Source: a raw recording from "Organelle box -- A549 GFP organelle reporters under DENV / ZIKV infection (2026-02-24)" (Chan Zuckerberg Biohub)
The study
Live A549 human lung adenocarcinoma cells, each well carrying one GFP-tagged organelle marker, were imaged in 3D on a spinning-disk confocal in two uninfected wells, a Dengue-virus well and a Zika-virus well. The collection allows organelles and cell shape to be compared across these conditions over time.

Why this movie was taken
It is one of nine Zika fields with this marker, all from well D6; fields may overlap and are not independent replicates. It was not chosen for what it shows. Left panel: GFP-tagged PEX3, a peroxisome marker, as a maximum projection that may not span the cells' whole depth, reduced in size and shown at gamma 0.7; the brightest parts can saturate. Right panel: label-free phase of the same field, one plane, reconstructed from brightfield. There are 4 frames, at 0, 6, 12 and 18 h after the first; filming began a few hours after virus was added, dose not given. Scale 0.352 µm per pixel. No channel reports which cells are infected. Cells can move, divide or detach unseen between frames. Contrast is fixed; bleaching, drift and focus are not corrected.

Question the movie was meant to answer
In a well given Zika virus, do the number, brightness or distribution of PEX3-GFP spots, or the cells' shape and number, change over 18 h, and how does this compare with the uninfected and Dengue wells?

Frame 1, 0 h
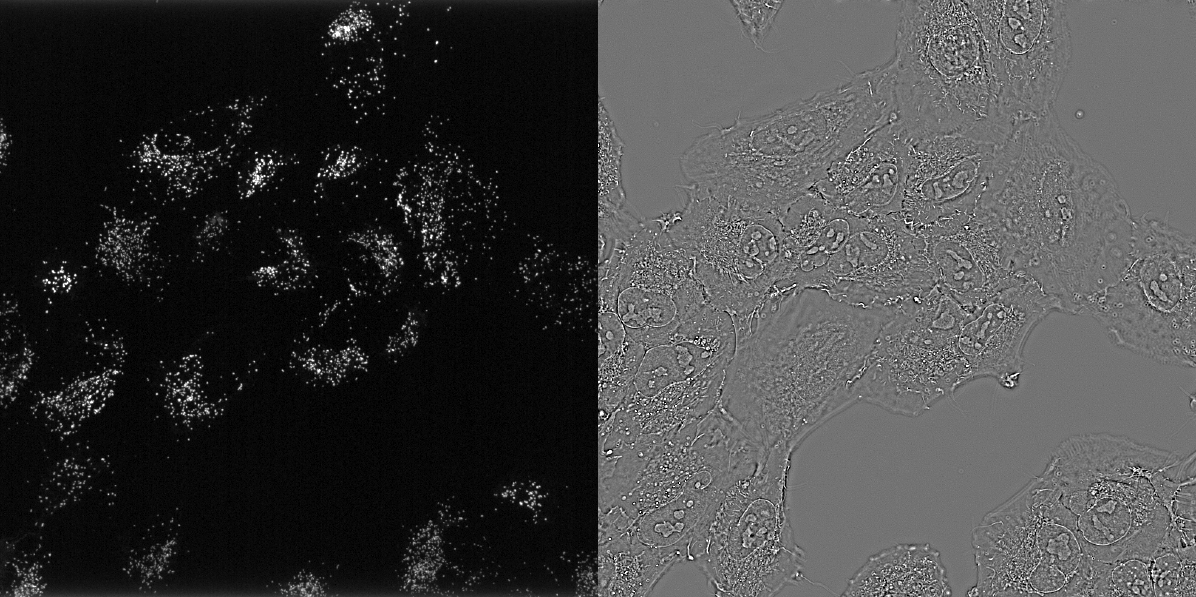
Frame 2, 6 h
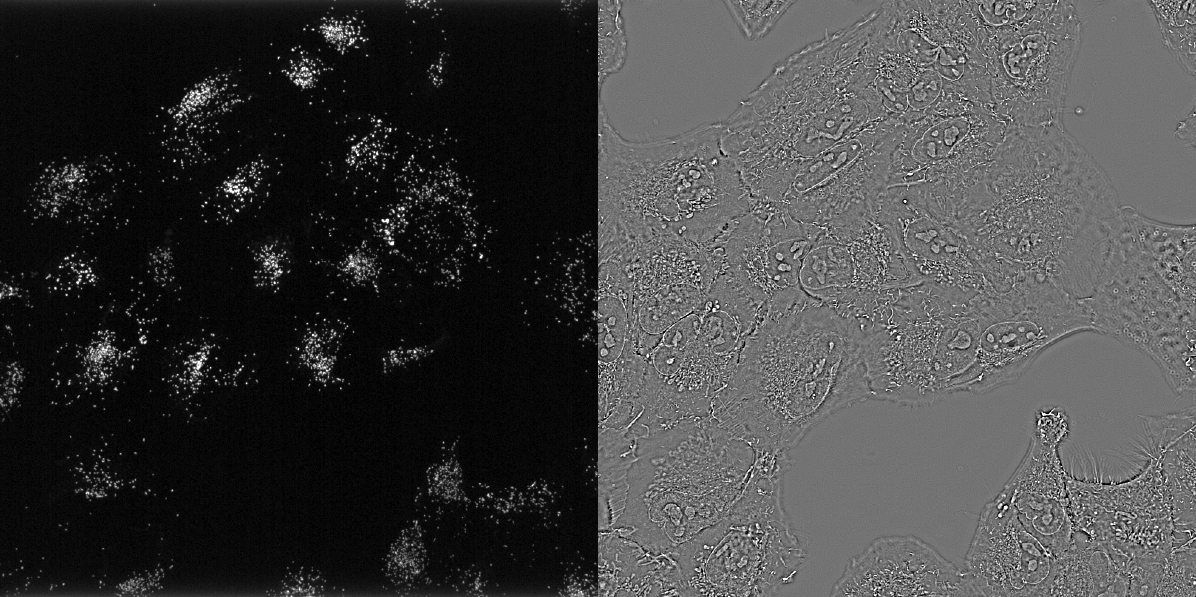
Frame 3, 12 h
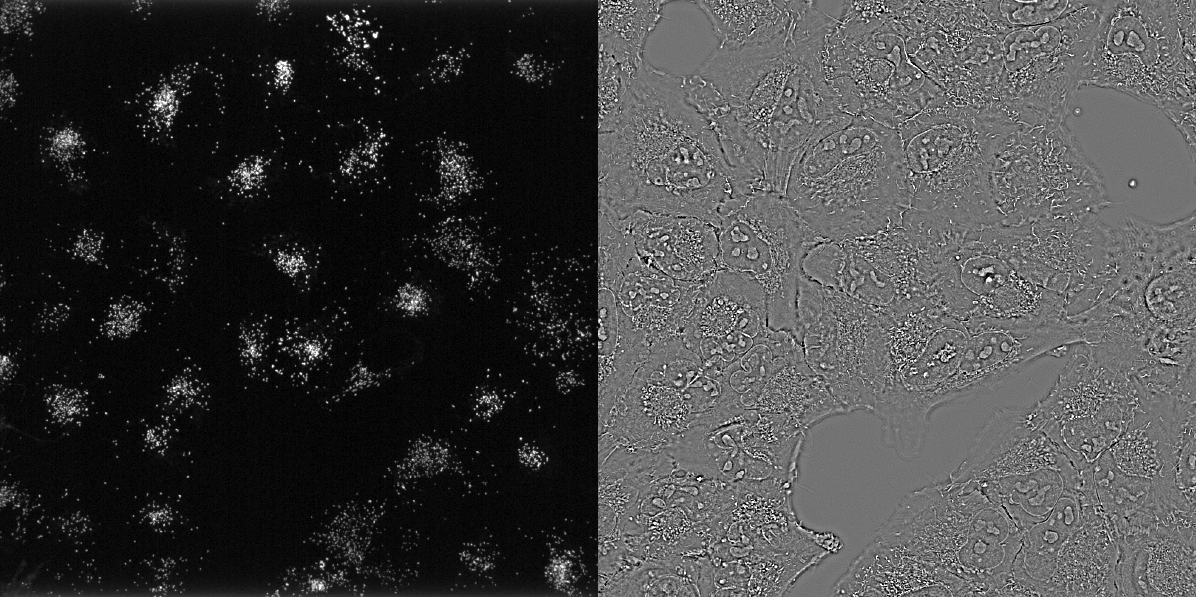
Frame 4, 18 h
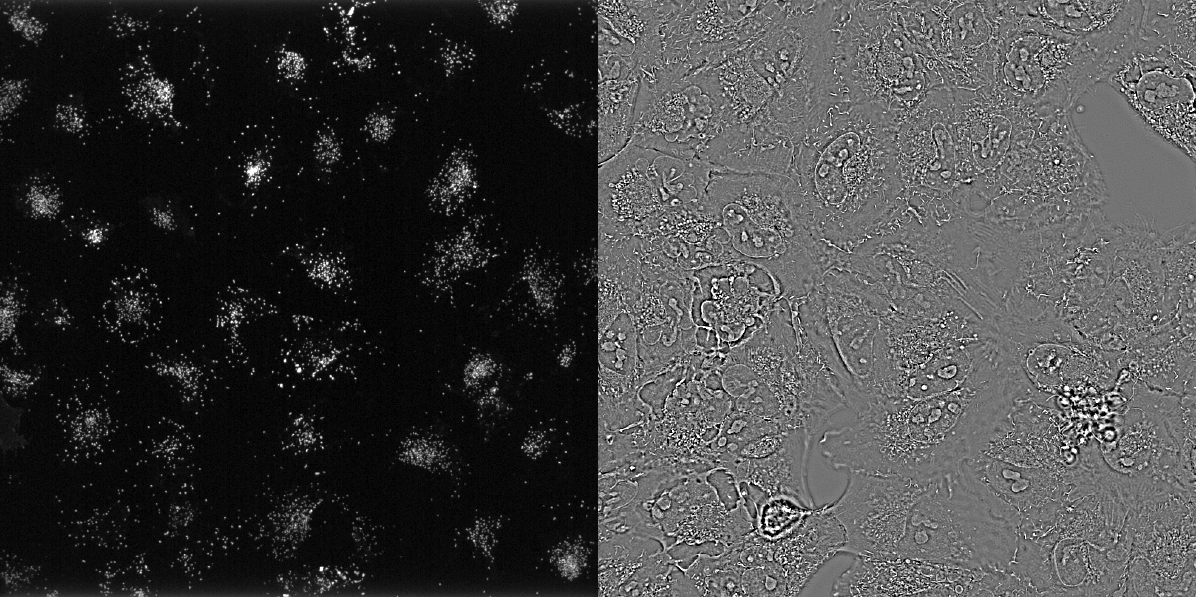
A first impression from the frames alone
Vacuolated cell with a two-zone peroxisome pattern: a central ball, an empty belt and an outer ring. Seen: at 18 h this cell has swollen, sharply outlined compartments in phase. Its PEX3-GFP puncta form a fine, rather dim central group, separated by a nearly empty belt from a thin ring of puncta. A compact group without a ring lay there at 12 h. Known from other work: Zika can drive large ER-derived vacuoles. Inference: swelling compartments may have pushed peroxisomes into a perinuclear core and a cortical rim without destroying them, so organelle layout could report vacuolation. If this is the same cell, the change took under 6 h. The uninfected fields examined showed no vacuoles as obvious, but infection is unreported here.

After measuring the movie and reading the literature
Peroxisome ring traces nuclear lobes in vacuolated cell
In one swollen cell from the Zika-virus well, the peroxisomes form a central cluster plus a thin outer string, but on two sides the empty belt between them looks like lobes of the nucleus rather than vacuoles, and rings or arcs around nuclei are also seen in uninfected wells.

What cannot be tested comes first. The z-stack, nuclear channel and infection status are not in these movies, and a test of whether outer puncta follow phase contours better than rotated copies failed in two look-alike cells (38% and 89% of rotations did as well), though it gave 2.5% in the target cell.

At 18 h the target cell is ringed by smooth, sharply edged pockets and its PEX3-GFP puncta form a fine central group with an outer string. The belt is milder than described: 8 puncta at 20-25 px from the core, then 18 in the next band, and nearly empty only on some sides. Survival of the peroxisomes is not secured: detected puncta rise from 77 to 102 since 12 h, but the brightest class is level (65 and 63) and total signal is 13% lower. The rise may be loss of crowding.

On the left and lower sides the belt coincides with rounded lobes holding nucleolus-like bodies, and the string runs along their far edges. Lobe interiors hold 3 puncta in 425 px and their outer rims 20 in 517 px. The regions were drawn after seeing the pattern. The largest pockets lie outside the string and hold 3 puncta in 873 px. I infer that nuclear lobes, which exclude peroxisomes, make these parts of the belt. At the top, two small clear compartments lie within the string and may be vacuoles, as the first reader thought.

Pocketed cells are seen in 3 of 3 Zika movies, about ten cells, and not clearly in one Dengue and two uninfected movies. All Zika fields come from one well and may overlap. An arc or string of puncta appears in 4 of the 10. Among 24 random uninfected clusters about 2 show a separate arc and about 3 a ring round the nucleus. These unblinded counts are too small to say that pockets cause the layout, and uninfected clusters rank 2nd and 7th on an arc score where the target ranks 6th of 726.

Maximum projection could move puncta above or below the nucleus onto the rim, and one phase plane cannot tell vacuoles from blebs or gaps. Six-hour spacing leaves the change and cell identity untracked.

The nearest paper opened, PMC6971992, reviews Zika-driven ER vacuoles and paraptosis-like death; Monel et al. could not be opened. Loss of peroxisomes with Zika is also reported. Only the peroxisome layout is left as new, and I found no report of it in my searches. It is best read as known vacuolation plus ordinary nuclear exclusion.

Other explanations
1. Vacuoles make the belt and push peroxisomes to a cortical rim (first reader): for, the two clear top compartments; against, nucleolus-like bodies in the other lobes and the largest pockets outside the string. About 20% for the left and lower belt.
2. Projection effect: a maximum projection can place puncta lying above or below the nucleus, or in an overlapping neighbour, onto the rim. The string follows this cell's lobe edges, but the z-stack is needed. About 10%.
3. Chance scatter or ordinary nuclear exclusion without any role for pockets: about 5 of 24 random uninfected clusters show an arc or nuclear ring against 4 of 10 pocketed cells, too few and unblinded to separate. About 45% that pockets play no part; compatible with the nuclear-lobe account.
4. Pockets are gaps beside a shrinking cell, or blebs, not vacuoles: one phase plane and pocket texture could not tell. About 35%, independent of the belt question.

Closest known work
Nearest opened: PMC6971992 (passages), a review of Zika-driven ER-derived vacuoles and paraptosis-like death. Same: large clear vacuoles in Zika-infected cells. Differs: the peroxisome search word returned no passage. Left as new: only the peroxisome layout in pocketed cells.
Monel et al. 2017, EMBO J (PMC5470047): could not be opened, so it may show organelle layout that I have not seen; known only through PMC6971992 and PMC9555206.
PMC9555206 (passages opened): vacuoles in Zika-infected neural progenitors by electron microscopy; no peroxisomes in passages read.
PMC6678468 (passages opened): Zika lowers peroxisome number by 60-70% at 48 h in fetal astrocytes; number, not layout.
PMC8874546 (passages opened): Zika capsid lowers peroxisome abundance in A549 cells.
PMC9431523 (passages opened): A549 impedance falls and cells round from about 24 h after Zika infection.
PMC10754076 (passages opened): ER gathers beside the nucleus in Zika infection.
PMC7381349 (passages opened): Zika organelle reorganization; peroxisomes mentioned only as a DENV topic in passages read.

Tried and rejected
Rotation test of outer puncta against phase contours: failed in two look-alike cells. Radial averaging: only a shallow dip. Generic arc score: does not separate Zika from uninfected clusters; viewed top hits are mostly ordinary nuclei or neighbours. Whole-panel phase correlation gave implausible shifts, so drift is unmeasured; a brightest-spot landmark check did not follow one object. Pocket texture did not tell vacuole from gap. Strong phase contrast covers 0.09-0.28% at 18 h in Zika fields against 0.01-0.04% in the others, but rounded and dying cells add to it. Not run: z-stack, nuclear channel, antigen stain, blind counting, unpocketed cells in the Zika well as a control.

